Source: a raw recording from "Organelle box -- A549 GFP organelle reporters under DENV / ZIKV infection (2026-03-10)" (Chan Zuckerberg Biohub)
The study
Live A549 human lung adenocarcinoma cells, each well carrying one GFP-tagged organelle marker, are imaged in 3D every 6 hours on a spinning-disk confocal in two uninfected wells, a Dengue virus well and a Zika virus well.

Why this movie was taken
It is one of 15 fields of the Zika virus well (D3) with this marker, part of a systematic collection for comparing organelles across conditions; it was not chosen for what it shows and may be uneventful. Left: GFP-tagged ACTB (actin cytoskeleton marker), a maximum projection that may not span the whole cell depth, gamma 0.7, fixed contrast, brightest parts may saturate. Right: label-free phase reconstructed from brightfield, one plane, same field. 0.353 µm per pixel; each panel is about 210 µm wide. Only 4 frames, at 0, 6, 12 and 18 h after the first; filming began a few hours after virus was added (exact delay and dose not given). No channel reports which cells are infected. Cells can move, divide or detach unseen between frames. No correction for bleaching, drift or focus.

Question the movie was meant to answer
Do the actin reporter's distribution and brightness, and the shape, number and phase appearance of the cells, change over 18 h in a Zika-virus-exposed well, and if so how?

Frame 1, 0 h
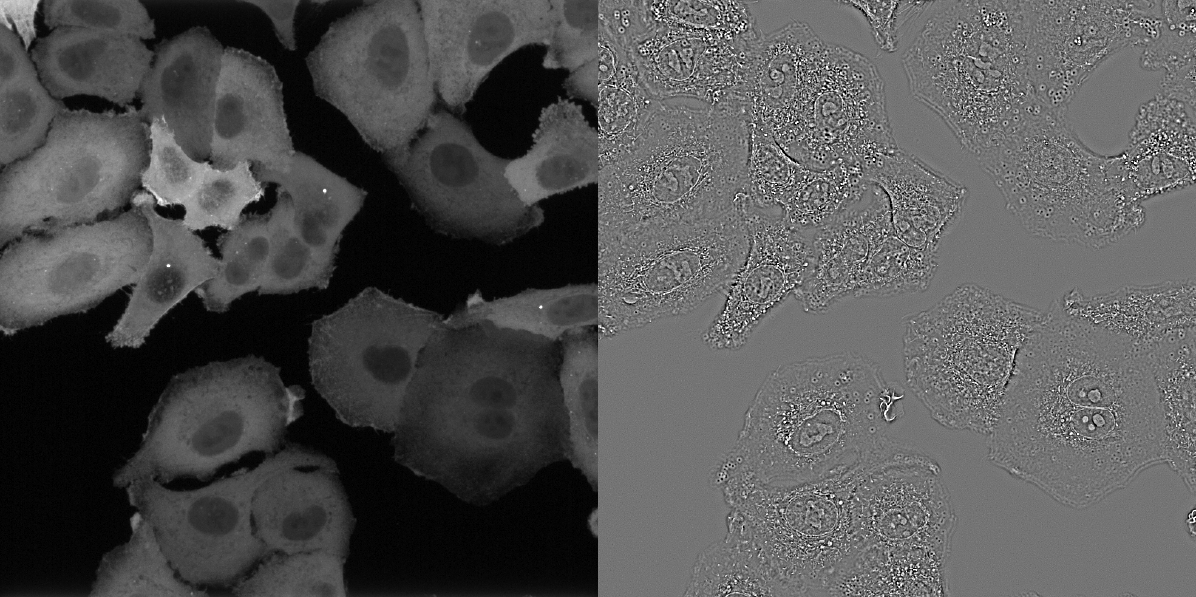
These A549 lung epithelial cells carry GFP-tagged β-actin, which cycles between soluble monomers and filaments that push out the cell edge, support adhesion and form the cortex. Here most of the reporter is diffuse in the cytoplasm, consistent with a large unpolymerised pool, although out-of-focus short filaments could look similar. Nuclei are dimmer, as expected because cells actively export actin from them. Polymerised actin shows mainly at the margins, where fine spikes and small ruffles fringe the free edges; thick stress fibres are scarce.

Zika virus replicates on remodelled ER membranes, and in other work it rearranges the cytoskeleton and can eventually cause vacuolation, rounding and death. The experiment asks whether such changes appear over 18 h, but nothing here identifies infected cells.

At this early stage the cells look healthy: flat, attached, in loose islands with open space to migrate into. Phase shows intact nuclei with nucleoli and granular cytoplasm, probably vesicles and lipid droplets. One large, dim cell has two nuclei, not unusual in this cancer line. Reporter level varies between cells; two small, adjacent bright cells may be recent daughters, their compact, thicker bodies adding to the signal. A few cells hold single intense puncta, possibly actin aggregates.

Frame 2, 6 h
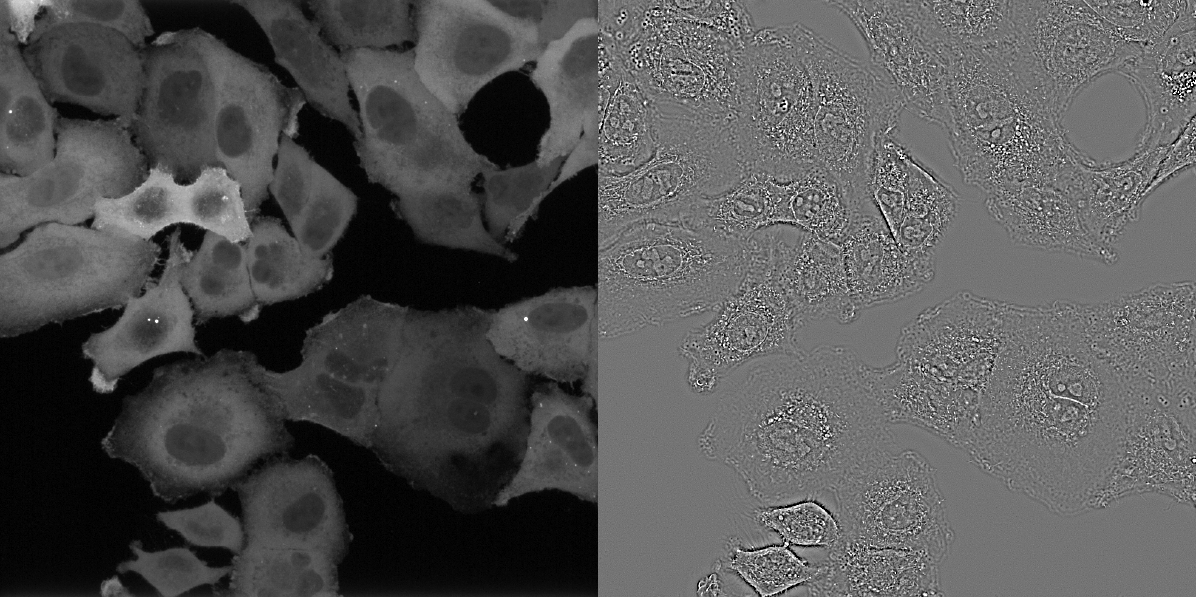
The cells spend these six hours migrating, rearranging contacts and probably dividing, and none shows clear cytopathic change. Neighbours have crept around the cell-free bay until it is a rounded, cell-lined gap, and the large single-nucleus cell now touches the dim cell beside it. This fits protrusion driven by actin polymerisation, with ruffles concentrated at a few free edges, as at the tail-like tip of the elongated cell.

Two small, angular cells with strong phase edges, each about 300-400 µm², sit where a broader cell of about 1,200 µm² lay. They touch at their tips, which suggests daughters still respreading, although contraction is possible. The dim cell beside the binucleate one had one nucleus and now shows two nuclear areas with scattered puncta and no visible boundary, so it may have divided without yet separating, or become binucleate.

The bright pair has spread and is joined by a broad neck with no visible boundary; late-separating daughters, overlapping neighbours or one binucleate cell all remain possible. In the cell with a nucleus next to the bay, a faintly actin-poor, granule-rich patch lies beside that nucleus, with reporter about 15% below the surrounding cytoplasm. Organelles crowded there could displace actin. Reporter elsewhere remains diffuse at similar brightness, with no obvious loss of cells.

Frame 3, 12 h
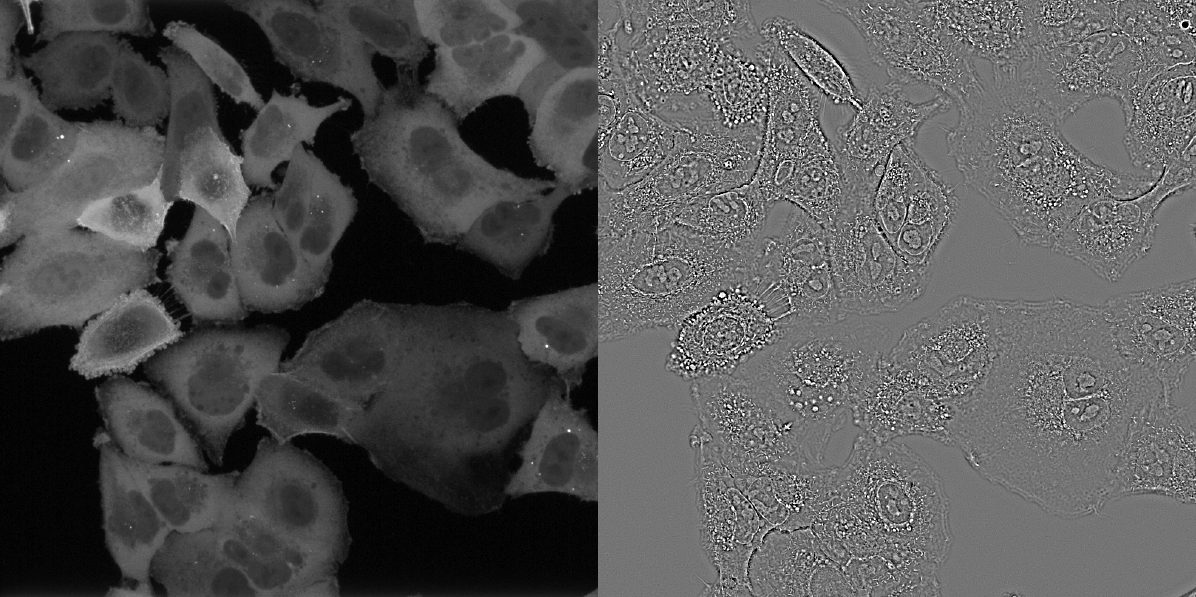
Membrane-rich, actin-poor zones now stand beside the nucleus in several cells, while most cells stay attached and migratory. In the cell bordering the bay, the patch next to the nucleus is about 14 µm across and packed with phase granules, so it is crowded cytoplasm, not a second nuclear lobe. The large cell near it holds a similar granular zone, with round reporter-free spots that match bright phase droplets. Flaviviruses gather ER into perinuclear replication compartments in other work (PMC10754076), and Zika clusters them on one side of the nucleus in A549 cells (PMC13288479). That is a plausible cause, but crowded organelles under stress could look alike and no infection is reported here.

The cell with the ruffling tail has contracted from about 870 to 700 µm². Its margin is crowded with actin-rich knobs and thin retraction fibres still tie it to a neighbour, so cortical contraction with blebbing is likely; early death or rounding before mitosis remain possible.

Division has probably continued. The dim cell's two nuclear areas now appear in two bounded cells. Near the bright pair, one cell has been replaced by an elongated, phase-bright cell touching a neighbour of equal reporter level at its tip. The droplet-bearing cell has either narrowed or divided, since a smaller cell of matching brightness lies beside it. The bright pair is now two separate cells, and the angular cells have respread.

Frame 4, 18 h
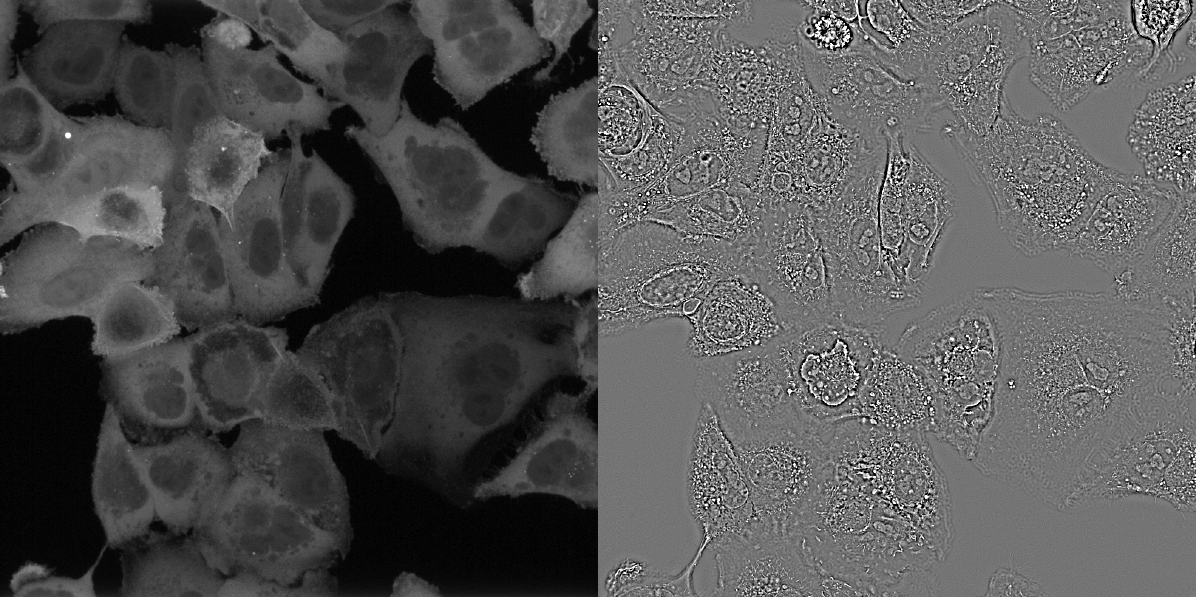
Perinuclear compartments have enlarged and now displace actin strongly in several cells, in two forms. In the cell bordering the bay, the granule-packed zone beside the nucleus has become as actin-poor as the nucleus itself, and the two together have grown from about 280 to 450 µm². Dense membrane clusters fit better than fluid vacuoles, as in Zika replication compartments (PMC10754076). In the apparent droplet-bearing cell, a scalloped, actin-poor belt surrounds a granular core containing the nucleus, and a sharp phase contour follows the core's edge. Merged swollen vacuoles would give that clear belt; ER-derived vacuolation is known in Zika infection (PMC6971992). A round, sharply outlined compartment has also appeared in a cell at the field's edge, its nucleus pushed aside, although one cell engulfed by another could look similar. The dim cell beside the binucleate one is mottled and coarse around its nucleus. Infection is plausible, but stress cannot be excluded and no cell is identified as infected.

The contracted cell has not respread: its footprint has fallen further, from about 700 to 550 µm². It has a single nucleus and fewer knobs and its long retraction fibres are gone, so blebbing has eased while contraction persists. Another cell, at the field's edge, has a knobbed margin.

Where the elongated phase-bright cell lay, a rounded body about 13 µm across is packed with coarse granules, which fits a dying cell better than a mitotic one. Most cells remain attached with diffuse, slightly dimmer reporter; widespread death or actin collapse is absent.

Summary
Β-Actin cycles between a soluble pool and filaments that drive protrusion, adhesion and cortical tension. In these A549 cells the reporter stays mostly diffuse, with fine spikes and ruffles at free edges and few thick stress fibres.

At 0 h the cells are flat, attached and in loose islands. By 6 h they have migrated and remade contacts, two small angular cells are probably recent daughters, and a faint actin-poor, granular patch lies beside one nucleus. By 12 h such zones are clear in at least two cells, one with droplets, further divisions have probably occurred, and the brightest pair has separated. One cell has contracted under a knobbed, actin-rich cortex with retraction fibres.

By 18 h the perinuclear zones are larger and exclude actin strongly. Some are packed with granules, fitting clustered membranes; others are sharply outlined, fitting merged vacuoles. The contracted cell is smaller still, with fewer knobs, and one rounded granular cell is probably dying. The cytoskeleton still supports attachment and spreading in most cells. Identities across six-hour gaps are inferred.

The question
Partly answered. Actin distribution changes locally: perinuclear exclusion grows from 6 to 18 h, and one cell's cortex becomes knobbed. Median reporter brightness falls about 18%, but three fields from the uninfected wells fall 10-17%, so this is no specific loss. Shapes change through migration, probable division and contraction. Cells cover 67% of the field at 0 h and 77% at 18 h, and their number rises from about 30 to the high 30s, counting partial cells. In phase, granular perinuclear zones and sharp-edged compartments appear late. Comparable large, sharp-edged perinuclear compartments were not seen at 18 h in those three uninfected fields, but appear in two other fields of the Zika well, which supports a viral contribution. One Zika well, few fields and no infection marker prevent firm attribution. Lobed or multiple nuclei also occur without virus, and one uninfected cell stays covered in knobs, so neither is a virus signature.

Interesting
1. A granule-packed zone beside the nucleus of the cell bordering the bay goes from about 15% less reporter than its cytoplasm at 6 h to about 45% less at 18 h. In other work flavivirus-remodelled ER clusters grow, merge and converge beside the nucleus (PMC10754076), on one side of it in A549 cells (PMC13288479). I am confident of the exclusion, moderately of clustered membranes, and less of a viral cause. ER marker with NS3 or double-stranded RNA staining, imaged every few minutes in infected and uninfected wells, would test it.

2. The droplet-bearing cell at 12 h apparently becomes the cell with a scalloped, actin-poor belt at 18 h, suggesting that swollen compartments merge around a granular core. ER-derived vacuolation is known in Zika infection (PMC6971992), but engulfment of one cell by another could give a similar ring. Confidence is moderate for vacuoles; membrane and ER-lumen markers in 3D would distinguish them.

3. The knobbed cell shrinks from about 870 µm² at 6 h to 700 at 12 h and 550 at 18 h, while its knobs become fewer. Cortical contractility apparently outlasts the blebbing, and its fate is open. Confidence is moderate, since identity is inferred. Faster imaging with a caspase reporter, with and without ROCK inhibition, would test it.

